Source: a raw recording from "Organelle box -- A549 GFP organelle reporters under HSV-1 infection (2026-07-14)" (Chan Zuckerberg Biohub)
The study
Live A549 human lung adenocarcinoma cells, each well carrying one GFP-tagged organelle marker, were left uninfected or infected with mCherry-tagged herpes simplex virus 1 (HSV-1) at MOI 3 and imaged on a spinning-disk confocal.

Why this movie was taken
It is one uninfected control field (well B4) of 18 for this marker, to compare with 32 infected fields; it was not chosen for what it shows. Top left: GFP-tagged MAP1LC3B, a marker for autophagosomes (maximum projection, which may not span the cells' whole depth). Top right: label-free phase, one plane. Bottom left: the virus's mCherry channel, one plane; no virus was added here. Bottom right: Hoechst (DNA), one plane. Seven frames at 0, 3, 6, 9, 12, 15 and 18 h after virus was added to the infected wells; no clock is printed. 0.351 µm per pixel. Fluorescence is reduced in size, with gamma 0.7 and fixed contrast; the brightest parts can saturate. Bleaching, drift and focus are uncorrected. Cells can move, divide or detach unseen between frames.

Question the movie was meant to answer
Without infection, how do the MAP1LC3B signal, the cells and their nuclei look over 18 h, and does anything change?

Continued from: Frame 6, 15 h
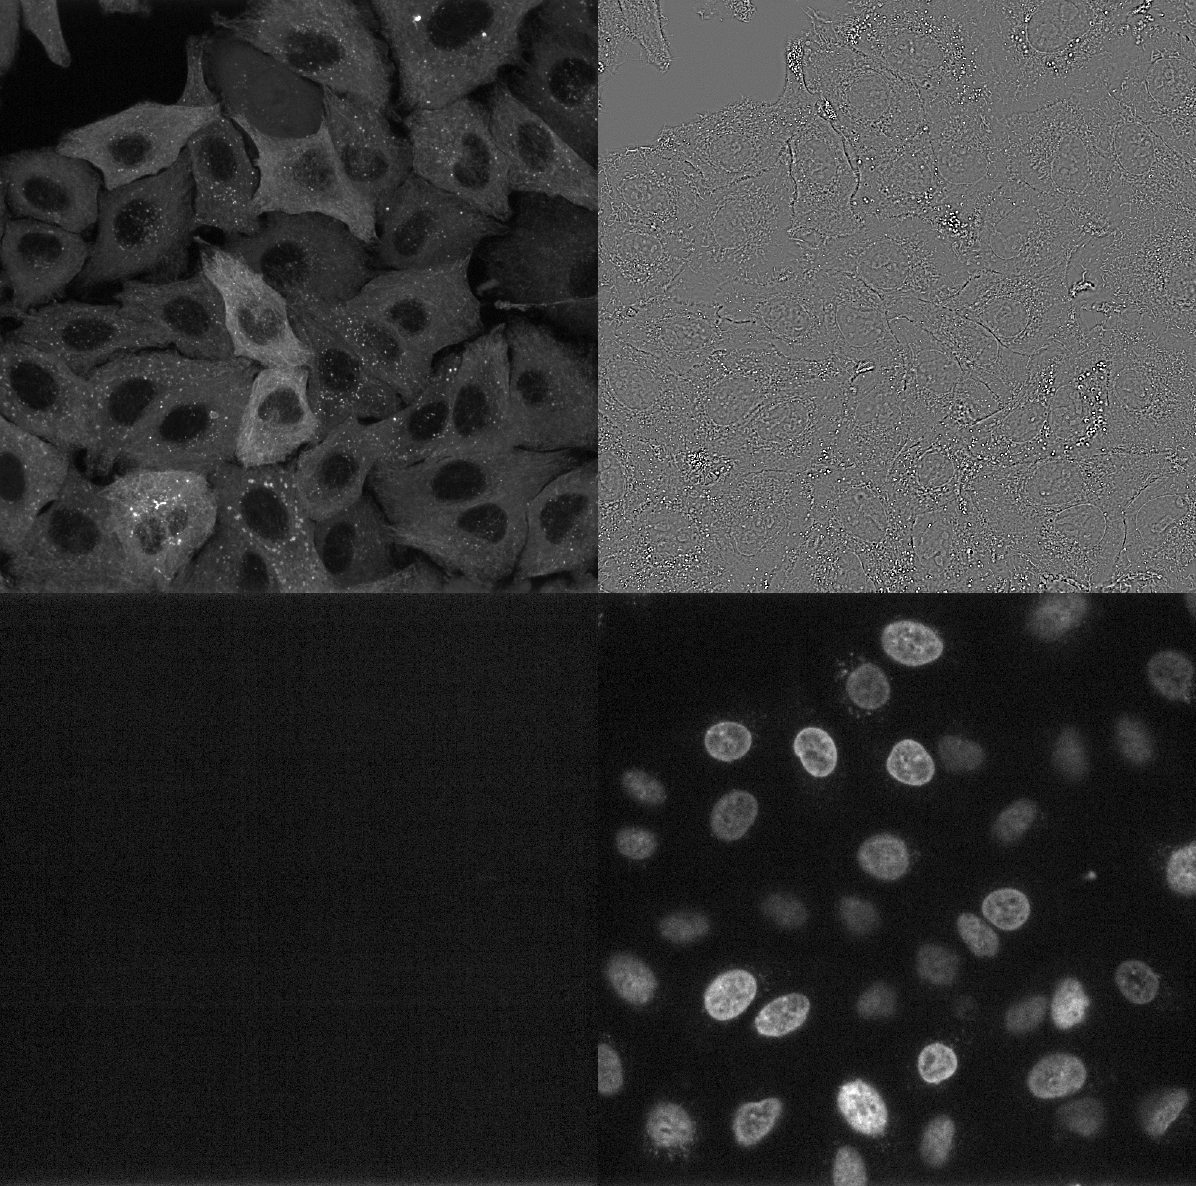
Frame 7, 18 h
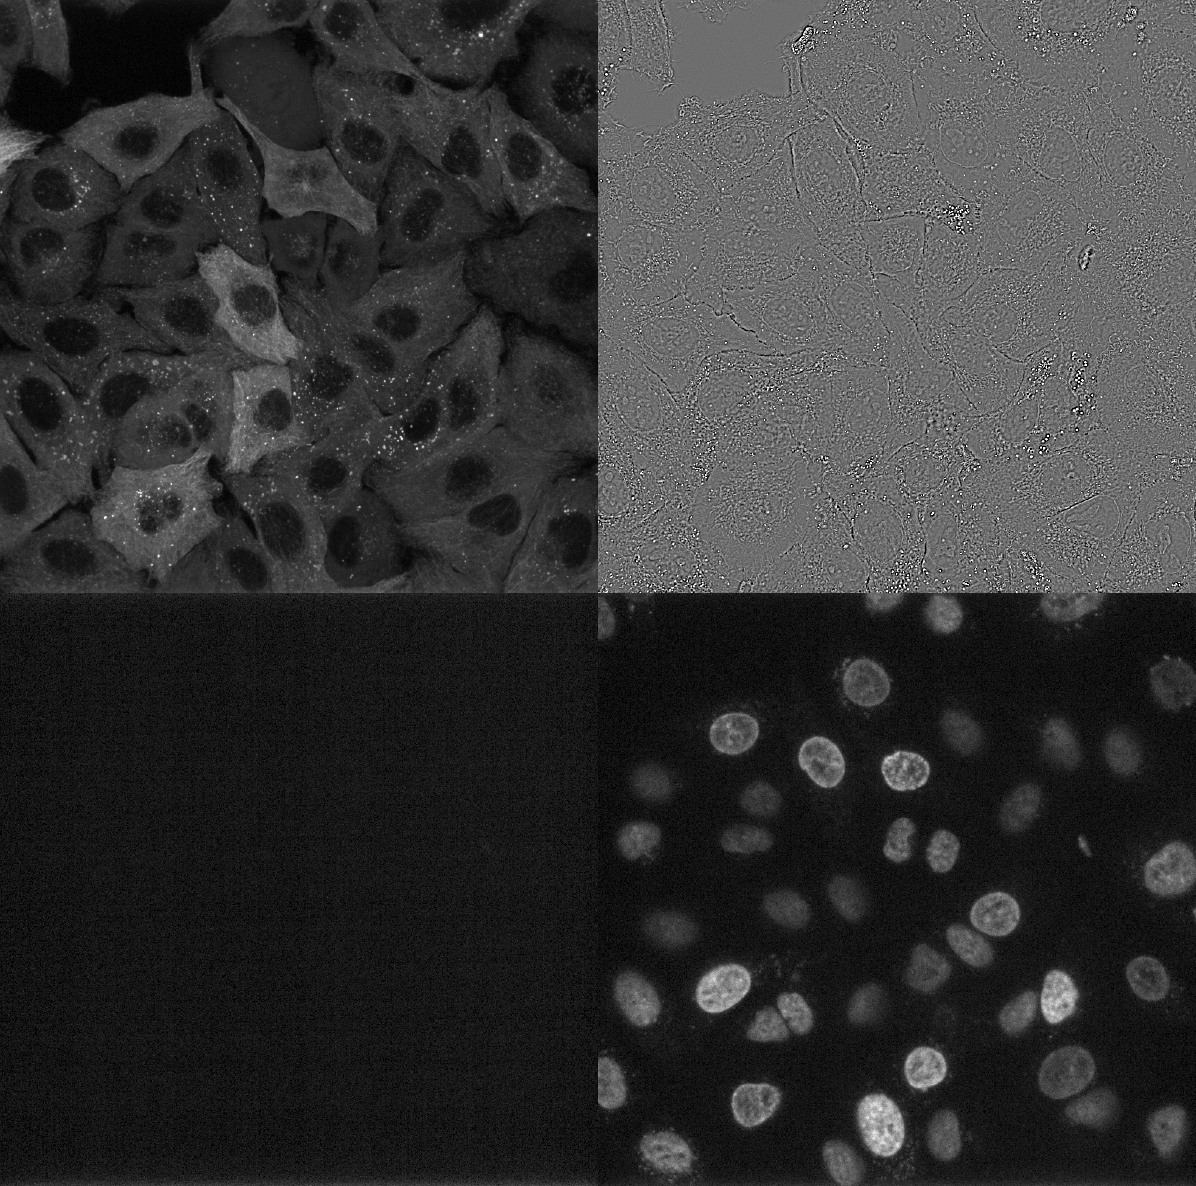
The uninfected cells are still dividing at 18 h. Three single nuclei (one in the centre, one left of it, one lower down) have each given way to a close pair of smaller nuclei in adjoining, dim LC3B cells. These are probably recent daughters, although mitosis fell between frames. LC3B is already excluded from their nuclei, as expected after envelope re-formation. A fourth division at the top edge is possible. One nucleus above the central pair has coarser, clumped chromatin, and a bright LC3B focus with radiating fibres, absent at 15 h, now lies against it. Together these fit prophase, with LC3B probably decorating a microtubule aster at the centrosomes.

The large perinuclear puncta noted at 15 h have shrunk and thinned out in both lower-edge cells, the brighter one now spread into a polygon. The accumulation was therefore transient, fitting lysosomal clearance or dispersal. Larger puncta now gather in two upper cells, so LC3B varies by cell rather than rising throughout the field.

The smooth cell has widened and kept its nucleus, further supporting viability. No viral signal appears; this control therefore shows proliferation, remodelling and fluctuating, probably basal autophagy.

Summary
A549 cells turn over cytoplasm by autophagy: soluble LC3B is attached to autophagosome membranes, forming puncta that disappear as lysosomes degrade them. Punctum number reflects both formation and clearance. Throughout, most cells kept diffuse LC3B, dark nuclei and varying puncta, consistent with basal autophagy. The cells migrated and spread, and one extended a lamella at 3 h and withdrew it by 6 h. Nuclear pairs replaced single nuclei by 3 h. At 9 h that same cell was in prometaphase beside a blebbing pair, probably in late anaphase or telophase; both sites held spread cells by 12 h. Another probable anaphase or telophase at 12 h gave two flattened cells by 15 h. LC3B lost its nuclear exclusion in the prometaphase cell and was excluded from daughter nuclei later. Large perinuclear puncta at 15 h had shrunk in two cells by 18 h, when three more daughter pairs appeared and another cell looked to be in prophase. The group filled most internal gaps.

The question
Uninfected cells remain spread, motile and dividing, with intact interphase nuclei, variable LC3B puncta and no viral mCherry. Crowding is the main change: visible nuclei rise from roughly 34 at 0 h to 44 at 18 h, and LC3B-positive cells cover about 66% of the field at first and 91% at the end, although cells crossing the edges and single-plane focus make the count approximate. Puncta vary cell by cell without a field-wide rise; their density eases from about 25 to 20 per 1,000 µm², mostly by 6 h. Diffuse LC3B around nuclei dims by about a quarter over 18 h. A second field of this well dimmed by about a fifth, but one field of another control well did not, so bleaching, dilution at division, flattening or lower expression cannot be separated. The movie answers clearly for cells and division (9, 12, 15 and 18 h), but only partly for autophagy, because flux and bleaching were not measured. Hoechst dips at 3 h, recovers, and is dimmer again from 12 h; focus, bleaching or dye dilution could cause this, so it cannot be assigned to chromatin. This is one field of 18.

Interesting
1. The smooth cell at the upper edge kept nearly uniform signal, with equal nuclear and cytoplasmic levels and only sparse faint puncta, for 18 h, dimming by roughly half while it spread and kept its nucleus. It may contain cleaved, freely diffusing GFP, lack the reporter and autofluoresce, or retain LC3B in its nucleus; EGFP-LC3 is even enriched in COS-7 and HeLa nuclei (PMC2843706). The pattern is clear; the cause is a guess. Spectral imaging and FRAP, then LC3B antibody staining, could separate these.

2. Puncta became hard to see in the prometaphase cell and were visible in its daughters. Autophagosome formation is repressed in mitosis, but LC3 puncta are a poor measure of it (PMC7138195), and rounding may hide them. Confidence is low with one clear example. Frequent z-stacks of uninfected cells with short-lived early markers such as ATG13 or WIPI2 would test this.

3. Several spread cells carried LC3B along fibres from 0 h, strongest in one low cell and again in a cell entering at the left edge at 18 h. LC3B also brightened inside the prometaphase ring at 9 h, in paired foci between new daughters at 12 h and in an aster beside a probable prophase nucleus at 18 h. These are places where microtubules gather, so microtubule binding is likely, but high expression could promote it. Tubulin co-imaging, nocodazole and lipidation-deficient LC3B G120A would test it.

